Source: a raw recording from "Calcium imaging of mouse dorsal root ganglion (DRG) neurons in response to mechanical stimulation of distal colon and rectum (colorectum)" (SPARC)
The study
The authors keep mouse ganglia (T12 to S1) connected to the distal colon and rectum in a warm Krebs bath, stimulate the colorectum mechanically and then chemically, and record which sensory neurons respond and where they lie.

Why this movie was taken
It is one of many recordings, made to characterise colorectal sensory neurons across ganglia. Here, the L6 ganglion of mouse 20200907 (saline group); stimulus, read from the file name: graded colorectal distension, in steps from 15 to 60 mmHg. VGLUT2 sensory neurons express GCaMP6f (brighter when calcium rises). Only a small share of a ganglion's neurons serve the colon. Left: widefield fluorescence, reduced in size. Right: the same field, aligned, showing each spot's rise over baseline relative to its surroundings (black none, white 14%), lightly smoothed in space and time; it hides field-wide changes, and focus shifts, movement or debris can light it up. Rings or crescents there when tissue shifts are probably dust on the optics. The 175 frames are one in 7 of 1225, so brief events can be missed. No time stamps (complete recordings of this series last about 30 to 35 s); stimulus onsets and scale are not recorded. Nobody chose it for what it shows; it may be uneventful.

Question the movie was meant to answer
Do any neurons in this ganglion change their calcium signal during colorectal distension, and if so which, when and for how long?

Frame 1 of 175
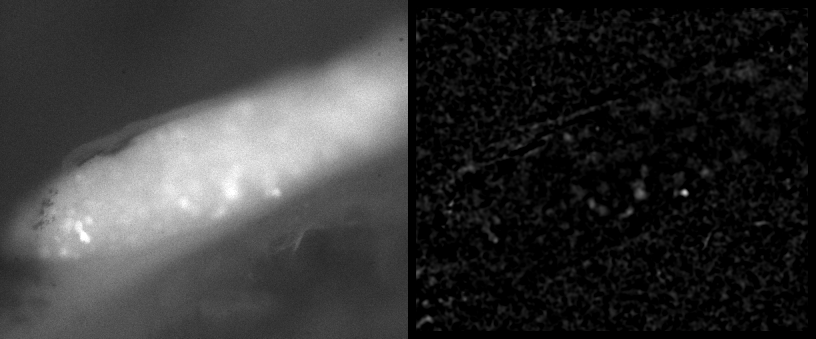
The L6 dorsal root ganglion holds the cell bodies of sensory neurons, each with one axon branch reaching the periphery and another entering the spinal cord. A small minority innervate the colorectum, and at this level they do so through the pelvic nerve; splanchnic colorectal afferents have their somata in thoracolumbar ganglia (PMC6288476). Distension stretches their endings in the gut wall, opening mechanically gated channels. If the endings fire, spikes travel up the pelvic nerve and can invade the soma, where voltage-gated calcium channels open and GCaMP6f brightens. Graded pressure should therefore separate low-threshold from high-threshold afferents, the latter including many nociceptors.

At this first frame the ganglion appears largely at rest. VGLUT2 neurons give a broad, blurred glow because many labelled somata overlap in depth, and only a few stand out, along one margin and in a very bright cluster at the tapered end. That cluster barely exceeds its own baseline, so its brightness probably reflects strong expression or steadily high calcium, perhaps from injury, rather than a response.

One small soma near the margin is clearly above baseline, and several neighbours are faintly so. They may be ending earlier or spontaneous activity, but faint lines along the ganglion's edge suggest slight displacement, which could also lift bright cells. Without a known stimulus onset, none can yet be called distension-responsive.

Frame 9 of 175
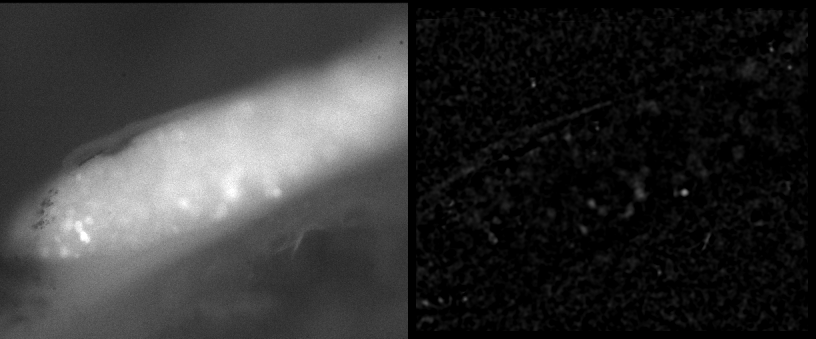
The ganglion starts to be pulled sideways at about frame 7, probably the first mechanical sign of distension: a filling gut would tug the ganglion through the nerve that still connects them. The tissue moves by almost half a soma width within about half a second at the usual recording length. In two other recordings of this ganglion it begins to move at about the same frame, as a programmed pressure step would make it do, although no pressure trace confirms this.

No VGLUT2 neuron begins a clear calcium rise yet. The small soma at the margin and the few neighbours that were already above baseline hold almost steady until the ganglion moves, then dim by about a quarter as it does. Calcium clearance or bleaching would not wait for the tissue to shift, so position or focus is the likelier cause. The bright cluster at the tapered end still shows almost no rise of its own.

An afferent could well lag the gut: its ending must be stretched to threshold, and spikes must then reach the soma and load it with calcium.

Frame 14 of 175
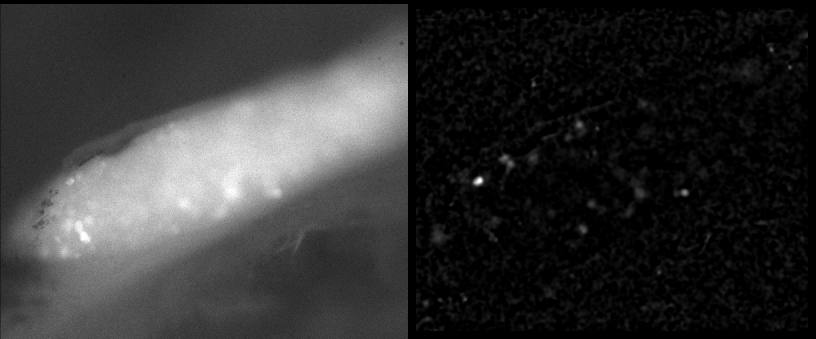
A small VGLUT2 neuron at the margin opposite the earlier-active cells, close to the tapered end, now shows the first clear candidate response. Its GCaMP6f signal appears about three frames after the ganglion began to shift, some 0.6 s at the usual recording length, and climbs steadily until it is the strongest rise in the ganglion and a distinct new spot in the raw fluorescence. Such a climb would fit a train of spikes reaching the soma, each adding calcium faster than it is cleared, and the short delay suits an afferent recruited by a first pressure step.

The displacement is nearly complete before this cell rises, so its climb does not simply copy the movement. Several weaker, blurrier patches along the same margin follow, one of them branched rather than soma-shaped. They may be other recruited cells, but they lie beside a changing edge outline, so tilt or focus could explain them. The earlier-active cells hardly change. Whether the new signal relaxes while the ganglion stays displaced should help separate firing from position.

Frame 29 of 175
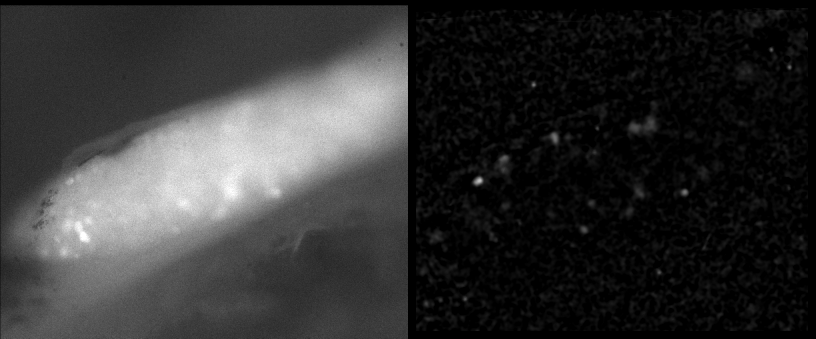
The leading cell's calcium changes while the ganglion is held almost still, which fits firing better than displacement. Its signal falls to about half its peak within about 1.3 s at the usual recording length, then climbs part of the way back by the end. Throughout, the ganglion keeps roughly the same displaced position, less than one soma width from the start. An initial burst that adapts, followed by renewed or continued firing, would give this course during a held pressure step.

As the leading cell fades, so does a soma farther from the tapered end. Midway through, another soma between them switches on and stays up, and a pair of blurred patches, probably deeper somata, appears one after the other. DRG somata have few direct synapses, so staggered onsets could reflect different thresholds or latencies as gut pressure builds.

Part of the earlier branched patch flickers, and another recording of this ganglion shows a compact soma active at the matching place, so it may contain a real neuron. The persistent edge outline beside it means movement can still contribute. The previously active cells on the opposite side remain nearly steady. Without a pressure trace, distension remains a likely rather than proven trigger.

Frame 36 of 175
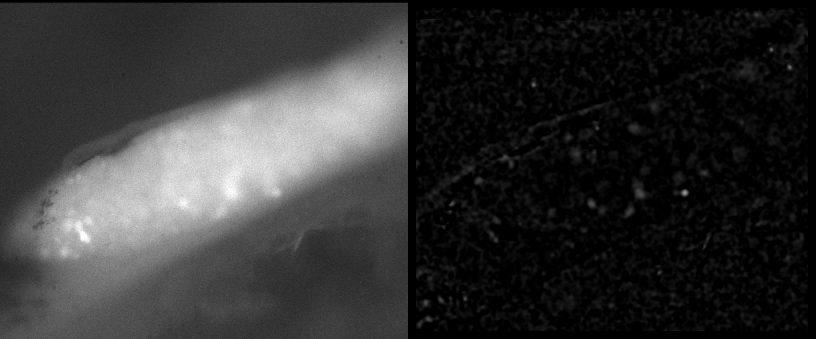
The first pressure step probably ends here. At about frame 32 the ganglion slides more than halfway back toward its starting position, and the VGLUT2 neurons along the active margin lose most of their signal. The soma farthest from the tapered end fades first. The leading cell holds until a frame or two after the ganglion returns, then declines, ending an episode of roughly five seconds at the usual recording length. The neuron between them briefly sharpens into small bright points before fading.

In the raw fluorescence the leading cell loses about half its extra brightness in roughly half a second and is still visibly raised at the end. That fits firing that stops as the gut relaxes, leaving pumps and buffers to clear calcium; in this kind of preparation GCaMP6f signals return to baseline within one to two seconds (PMC6513768).

The ganglion's edge and a fibre outside it become outlined as the tissue moves, so refocusing probably explains the sharpening and part of the fall. Neurons near the opposite margin brighten slightly as the ganglion moves back, the reverse of what they did when it was first displaced, so their signal mainly follows position.

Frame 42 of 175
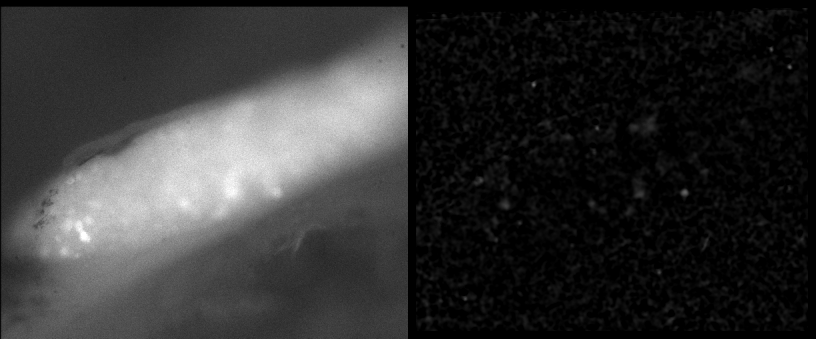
A second displacement of the ganglion begins at about frame 40, some six seconds after the first at the usual recording length, and probably marks the next pressure step. Within two frames the tissue has moved beyond its furthest position in the first episode. Before that the VGLUT2 neurons along the active margin finish returning to rest: the leading cell reaches baseline by about frame 38, as expected if calcium is being pumped out and buffered after firing.

In the final frame the leading cell starts to rise again, faintly, about two frames after the ganglion moved. It is too early to tell whether this will become a full response, but the order, movement first and calcium after, is the same as in the first episode.

The small soma at the opposite margin stays up while the ganglion is near its starting position and drops by about a third as it moves away, and the outline along the ganglion's edge nearly disappears at the same moment. That soma's dimming is therefore probably positional. A broad, blurred patch spreads beside an already faint soma deep in the ganglion, and a weaker one appears near the tapered end; they arrive with the shift and have no clear soma shape.

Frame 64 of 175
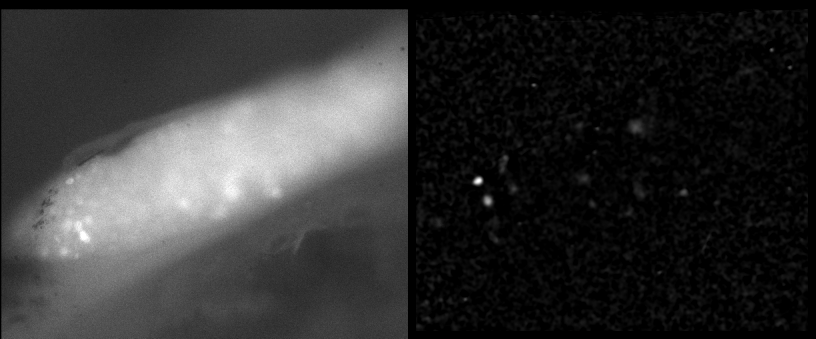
The leading cell, the small VGLUT2 neuron at the margin near the tapered end, responds again during what is probably the second pressure step. It climbs for about two seconds at the usual recording length, then holds at a plateau and stands out as a compact soma in the raw fluorescence. A neighbouring soma, silent in the first episode, starts slightly later, climbs for about three seconds and levels off. In each, continued firing could bring calcium in about as fast as it is cleared.

The ganglion is held at a nearly constant, larger displacement, a little over one soma width from its start, while both cells climb for seconds. The slow climb therefore does not follow the movement. The blurred patch deep in the ganglion and the one beside the pair change shape and strength, so they are not secure responses.

Sustained firing through a held stretch is what slowly adapting afferents do. If this is a higher pressure than the first, the neighbour's later recruitment would suit a higher threshold. Spontaneous activity is less likely now that two episodes have each followed a shift, but no pressure record settles it.

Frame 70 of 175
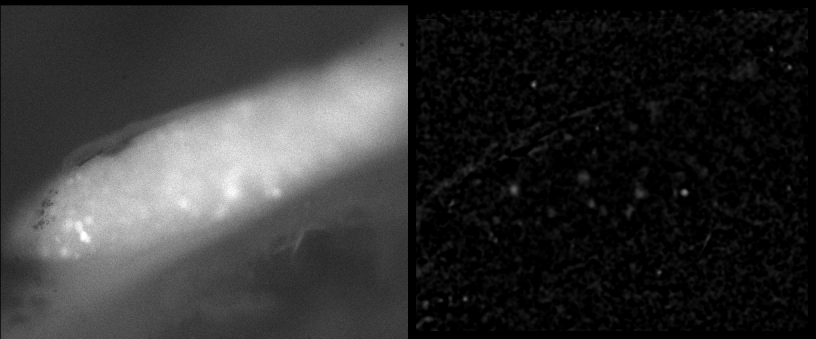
The second step probably ends at frame 65, when the ganglion slides part of the way back and the two VGLUT2 neurons near the tapered end begin to lose their raised signal. The neighbour starts to fade slightly first; the leading cell holds for one more frame. In the raw fluorescence both decline progressively over about a second at the usual recording length, and the leading cell keeps a visible residue at the end.

The ganglion completes most of its return within a frame, but the cells go on dimming for several frames after it has settled. That lag suits calcium clearance after firing stops better than a pure change of position. The outline of the ganglion's edge returns with the tissue, and focus may still account for part of the fall. A pressure drop would both relax the pull on the ganglion and stop the firing, which explains why movement and calcium end together.

A blurred soma just deeper than the pair brightens gradually as they fade, while the broad patch deep in the ganglion weakens. These opposite changes fit tilt as well as a new, weak response. The small soma at the opposite margin brightens, as it did when the ganglion moved back before.

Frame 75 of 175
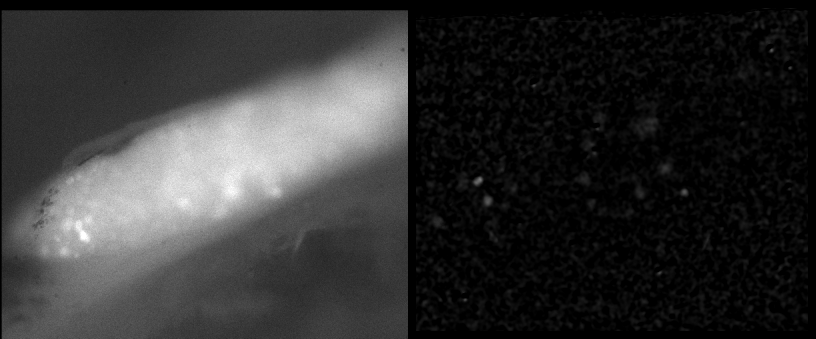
A third displacement of the ganglion begins at about frame 73, and the same two VGLUT2 neurons near the tapered end brighten again just behind it. This is probably the next pressure step, reaching the same two afferents. The ganglion moves most of the way within two frames; the neighbour shows a trace at once, and one to two frames later both stand out and are still climbing at the end. That is the order seen at the start of the two earlier displacements, stretch first and somatic calcium a fraction of a second after.

The deeper soma beside them does the reverse: it loses about two thirds of its signal as the edge outline disappears, so it seems to follow tissue position rather than firing. Because the shift and the rise nearly coincide, refocusing could add to the pair's first brightening. Their raw fluorescence goes on rising after most of the movement is over, however, which favours firing.

Broad, blurred patches farther along the ganglion strengthen too, and the small soma at the opposite margin dims, as it does whenever the ganglion is pulled this way.

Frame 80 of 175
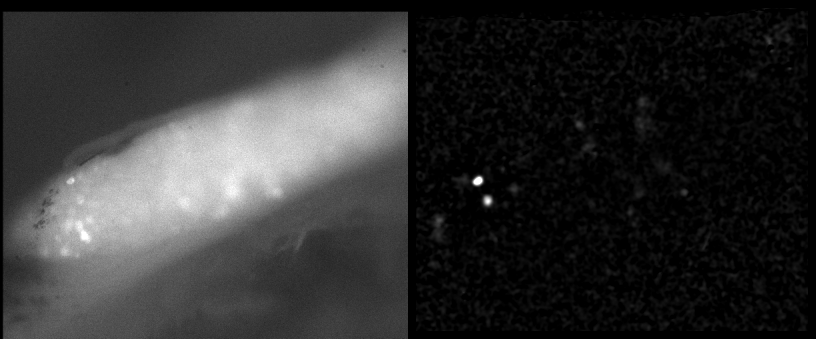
The same two VGLUT2 neurons near the tapered end now show the strongest and most cell-specific calcium rise so far. Both climb steeply over about 0.4 s at the usual recording length, then stay high for the remaining half second or so. The leading cell reaches the top of the display scale, but the raw fluorescence shows it as a distinct bright soma, well above its level in the previous episode. A burst of spikes, followed by continued firing, would give this course, and the steeper rise would suit a stronger stretch.

The ganglion is nearly settled at its new position while the climb continues, its edge outline stays absent, and the bright cluster nearby shows only a faint patch while the broad patches farther along weaken. Firing is therefore the better explanation, although slight local refocusing could contribute.

Their near-simultaneous rise fits a shared drive such as a pressure step, with other neurons not securely recruited, but the pressure itself is not recorded.

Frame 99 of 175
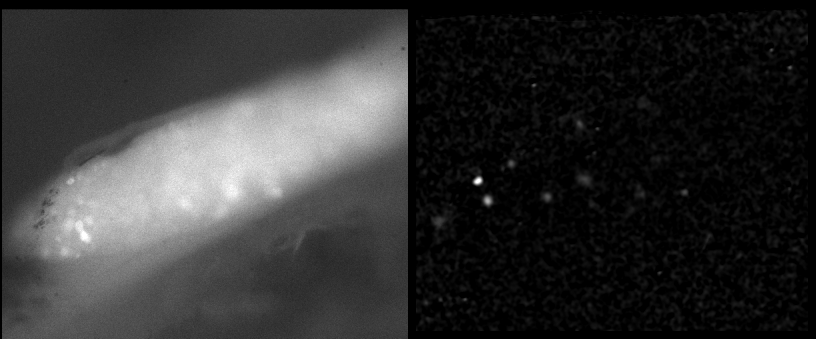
The two VGLUT2 neurons near the tapered end hold their calcium high for more than three seconds at the usual recording length, the strongest plateau so far. Continued firing, with entry balancing clearance, would produce this, as slowly adapting stretch-sensitive afferents do under held pressure in other preparations. The ganglion is held almost still, nearly two soma widths from its start. The right-hand display clips the leading cell, but its raw fluorescence rises a little to a maximum midway and eases slightly before the end, so any adaptation is modest.

At about frame 97 the ganglion starts to slide back, probably as the third step is released. The neighbour begins to fade with it, and the leading cell follows one or two frames later, so both are clearly dimmer by the end but still raised. This has the timing of the previous two offsets.

Meanwhile a blurred, probably deeper soma appears about a second in and persists, and another nearer the pair strengthens later. Staggered, lasting rises could mean higher-threshold or slower recruitment, but both are weak and could reflect focus.

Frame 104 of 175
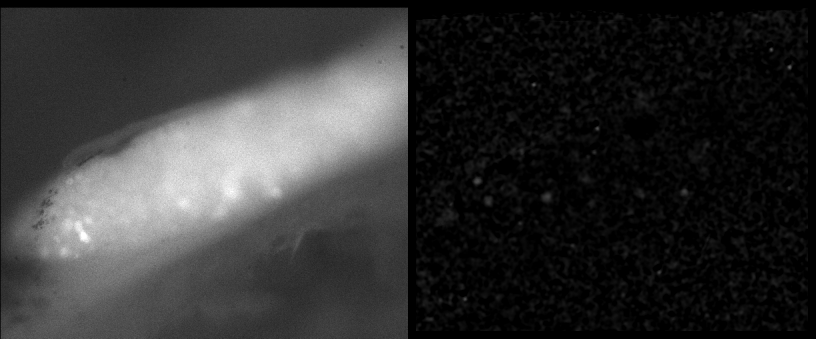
The two VGLUT2 neurons near the tapered end come off their plateau after the probable release of the third step. The neighbour loses most of its signal first, within about half a second at the usual recording length. The leading cell fades over about a second, and its soma no longer stands out in the raw fluorescence. Both keep a faint residue. The ganglion made most of its return by frame 100 and then barely moves, yet both cells go on dimming, so this graded, unequal decline suits calcium pumping and buffering after firing stops or slows.

Focus may still contribute a little. The smaller blurred patches fade too, and a dark spot opens deep in the tissue, where signal drops below its surroundings. Yet one blurred soma farther along and the small soma at the opposite margin barely change, so the loss is not uniform.

An easing of gut pressure, which would also slacken the pull on the ganglion, is the simplest common cause; adaptation of the endings could add to it, and no pressure record separates the two.

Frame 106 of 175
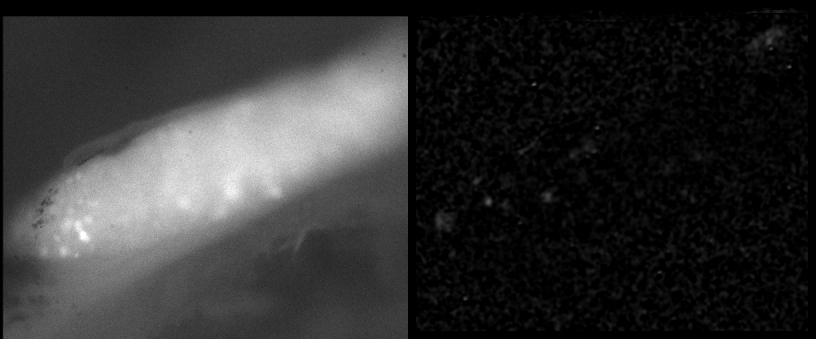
The fourth and largest displacement of the ganglion begins here, probably the highest pressure step. At frames 105 and 106 the tissue jumps by more than a soma width in a single frame, to a position beyond any reached before. Of the two VGLUT2 neurons near the tapered end, the leading cell has lost some of its residue and does not yet respond, whereas its neighbour brightens again slightly. With less than half a second at the usual recording length, that small rise could be early spikes or the shift itself.

The movement best explains the other new signals. A broad patch at the far, wider end, a blurred streak inside the ganglion and a stronger patch in the bright cluster all grow together as the edge outline returns, and none has a clear soma shape. The dark spot deep in the tissue fills in, while the small soma at the opposite margin fades, as it has at each earlier displacement. The blurred soma farther along from the pair stays raised. If the gut is being filled again, the leading cell should follow within a few frames, as it did after the other three shifts.

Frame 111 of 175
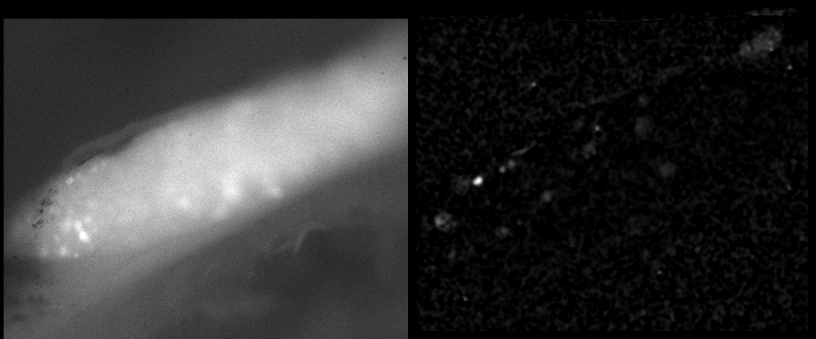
The leading cell, the small VGLUT2 neuron at the margin near the tapered end, responds a fourth time, again just behind a displacement of the ganglion. Its GCaMP6f signal starts up a frame after the big shift, climbs for nearly a second at the usual recording length, and the soma becomes distinct in the raw fluorescence. Renewed firing would load calcium at this pace. Its neighbour peaks early and then falls to near baseline over about a second, although it had responded in the two previous episodes. A brief discharge that stops, by adaptation or by block of spiking under strong stretch, would give this; both are guesses, and focus may contribute.

The ganglion makes most of its move before the leading cell climbs, and a second recording of this ganglion shows two cells in the same arrangement behaving alike after its own shift, so one awkward focal plane is unlikely to explain both.

Movement remains a better account for the weaker signals: the edge outline lengthens, two small spots light up beside the edge late on, a blurred patch deeper in the ganglion peaks early and weakens, and the far-end patch strengthens.

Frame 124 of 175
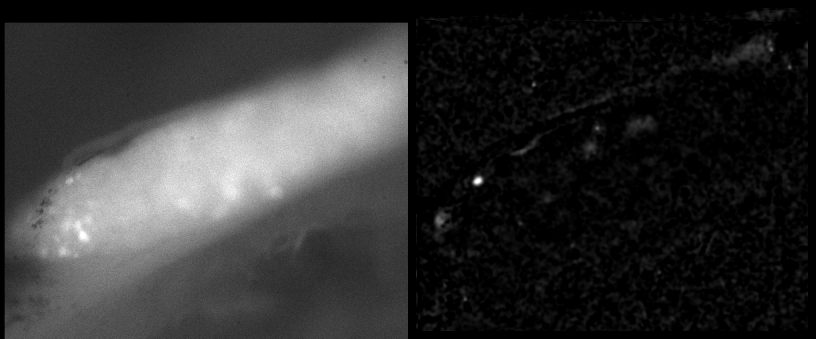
The leading cell near the tapered end holds its calcium high for the whole interval, over two seconds at the usual recording length, while the ganglion stays strongly displaced. Sustained firing during a held pressure step would give this plateau. It wavers rather than staying flat, dipping and recovering twice, as firing at an uneven rate would. In the raw fluorescence it is lower than in the third episode, so the signal does not simply grow with each displacement. Adaptation, or blurring as the ganglion reaches its furthest position, about three soma widths from the start, could account for that.

The two spots just along the margin fade, one briefly returns, and both are gone by the end. Patches deeper in the ganglion and at the far end fade or change shape, as shifting tissue would make them, and the edge outline lengthens as the ganglion creeps a little farther.

The former partner stays near baseline, with no more than a faint flicker. If this is the highest pressure, it is driving one of the pair and not the other.

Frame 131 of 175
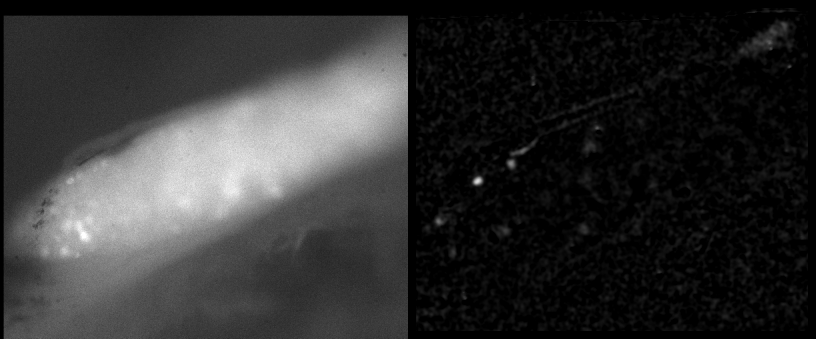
The fourth step probably ends at frame 130. The ganglion slides back by about a soma width in two frames, and the leading cell near the tapered end, which had kept its calcium high for another second at the usual recording length, starts to dim. Its decline is slight so far, as expected if firing has just slowed and clearance is only beginning to win; at the earlier releases too it lagged the movement by a frame or more.

A second compact soma farther along the same margin starts faintly about halfway through and strengthens to the end, though it stays weaker than the leading cell. It lies where part of the branched patch flickered earlier, and each flicker has lasted about a second, which would suit a neuron firing single spikes or short bursts. Its place beside a bright, shifting edge line makes refocusing a strong alternative.

The broad deep patch fades out and the bright cluster's patch weakens, while two faint spots appear deeper in the ganglion, and the edge outline thins and splits as the tissue moves.

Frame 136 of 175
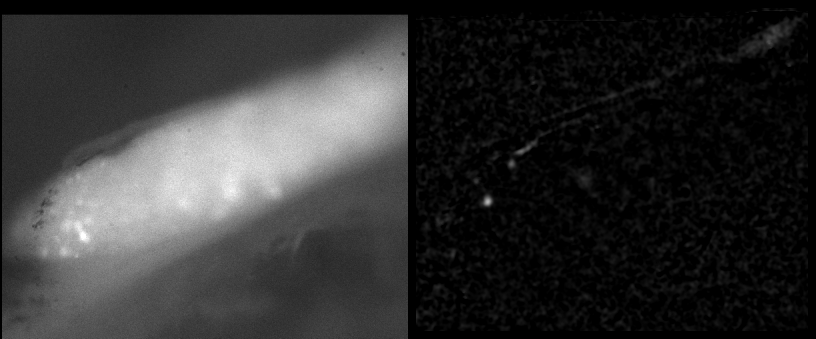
After the probable release of the fourth step, the calcium signal passes from one VGLUT2 neuron to a near neighbour at the tapered end. The leading cell, raised for more than four seconds at the usual recording length, fades smoothly to a trace, as it did after each earlier release, so firing has probably stopped and calcium is being cleared. As it falls, its former partner, a compact soma just deeper at the same place as before, climbs steadily from near baseline to become the strongest rise in the ganglion. Both spots are visible together at fixed positions, so this is two cells rather than one soma sliding.

The partner's late rise is unusual for a stretch-sensitive afferent. It might be an after-discharge, recovery from block under strong stretch, or a response to gut contraction as pressure falls; all are guesses. The ganglion has just moved back to where the partner was bright in the third episode, so refocusing is another possibility. However, the tissue settled within about two frames, whereas the cell climbs for about five. The soma farther along the margin dips and partly recovers, so it is not steadily recruited.

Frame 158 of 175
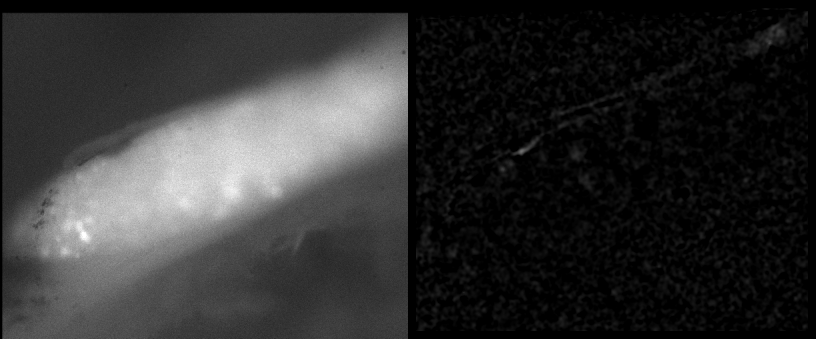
The VGLUT2 neuron that took over near the tapered end holds its calcium for about 1.3 s at the usual recording length, then returns to rest. Most of its signal goes within roughly 0.7 s, a small second hump and a faint residue last another second or more, and by the end it is gone. A fast fall with a slow, uneven tail fits firing that thins out and stops, leaving pumps and mitochondria to clear the remaining calcium. The ganglion stays almost motionless throughout, so displacement does not explain the fall, although a small focus change could.

The leading cell has lost its trace and does not recover as its neighbour fades, so the two are not simply trading brightness, which favours two independently firing cells.

The soma farther along the margin flickers and weakens, in brief rises of about a second that would suit occasional spikes, but it lies beside the edge line. A deep blurred patch comes and goes, and a patch beside the edge appears briefly, so none is a secure response. No further displacement follows and no new neuron is recruited, as expected if the gut is no longer being distended.

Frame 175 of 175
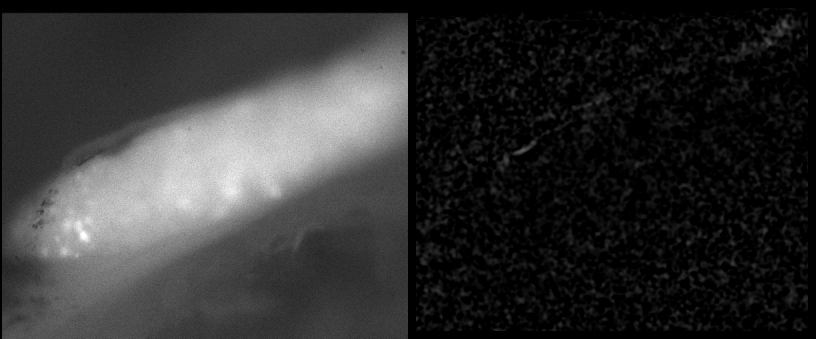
The ganglion ends the recording quiet. No VGLUT2 neuron starts a calcium response over the last three seconds or so at the usual recording length, and the leading cell and its neighbour near the tapered end stay at baseline. The deep blurred patch fades early, and the spot beside the edge only flickers. The ganglion rests almost motionless at about the position it held during the third episode, when the pair was brightest, and pigment spots beside the pair are about as sharp as they were then. Displacement alone therefore does not light these cells.

Across the movie, the best answer to the question is two neighbouring neurons, with a third, weaker candidate along the margin. The ganglion was displaced four times, each time farther, for about five seconds with short returns between, which closely fits four rising pressure steps. The leading cell rose behind each shift and fell after each return. The neighbour rose in the second and third, was largely silent in the fourth and fired after it. So few active cells would fit the small share of the ganglion serving the colon. Distension-evoked firing is now the likeliest explanation for the leading cell, although the pressure itself is not recorded.

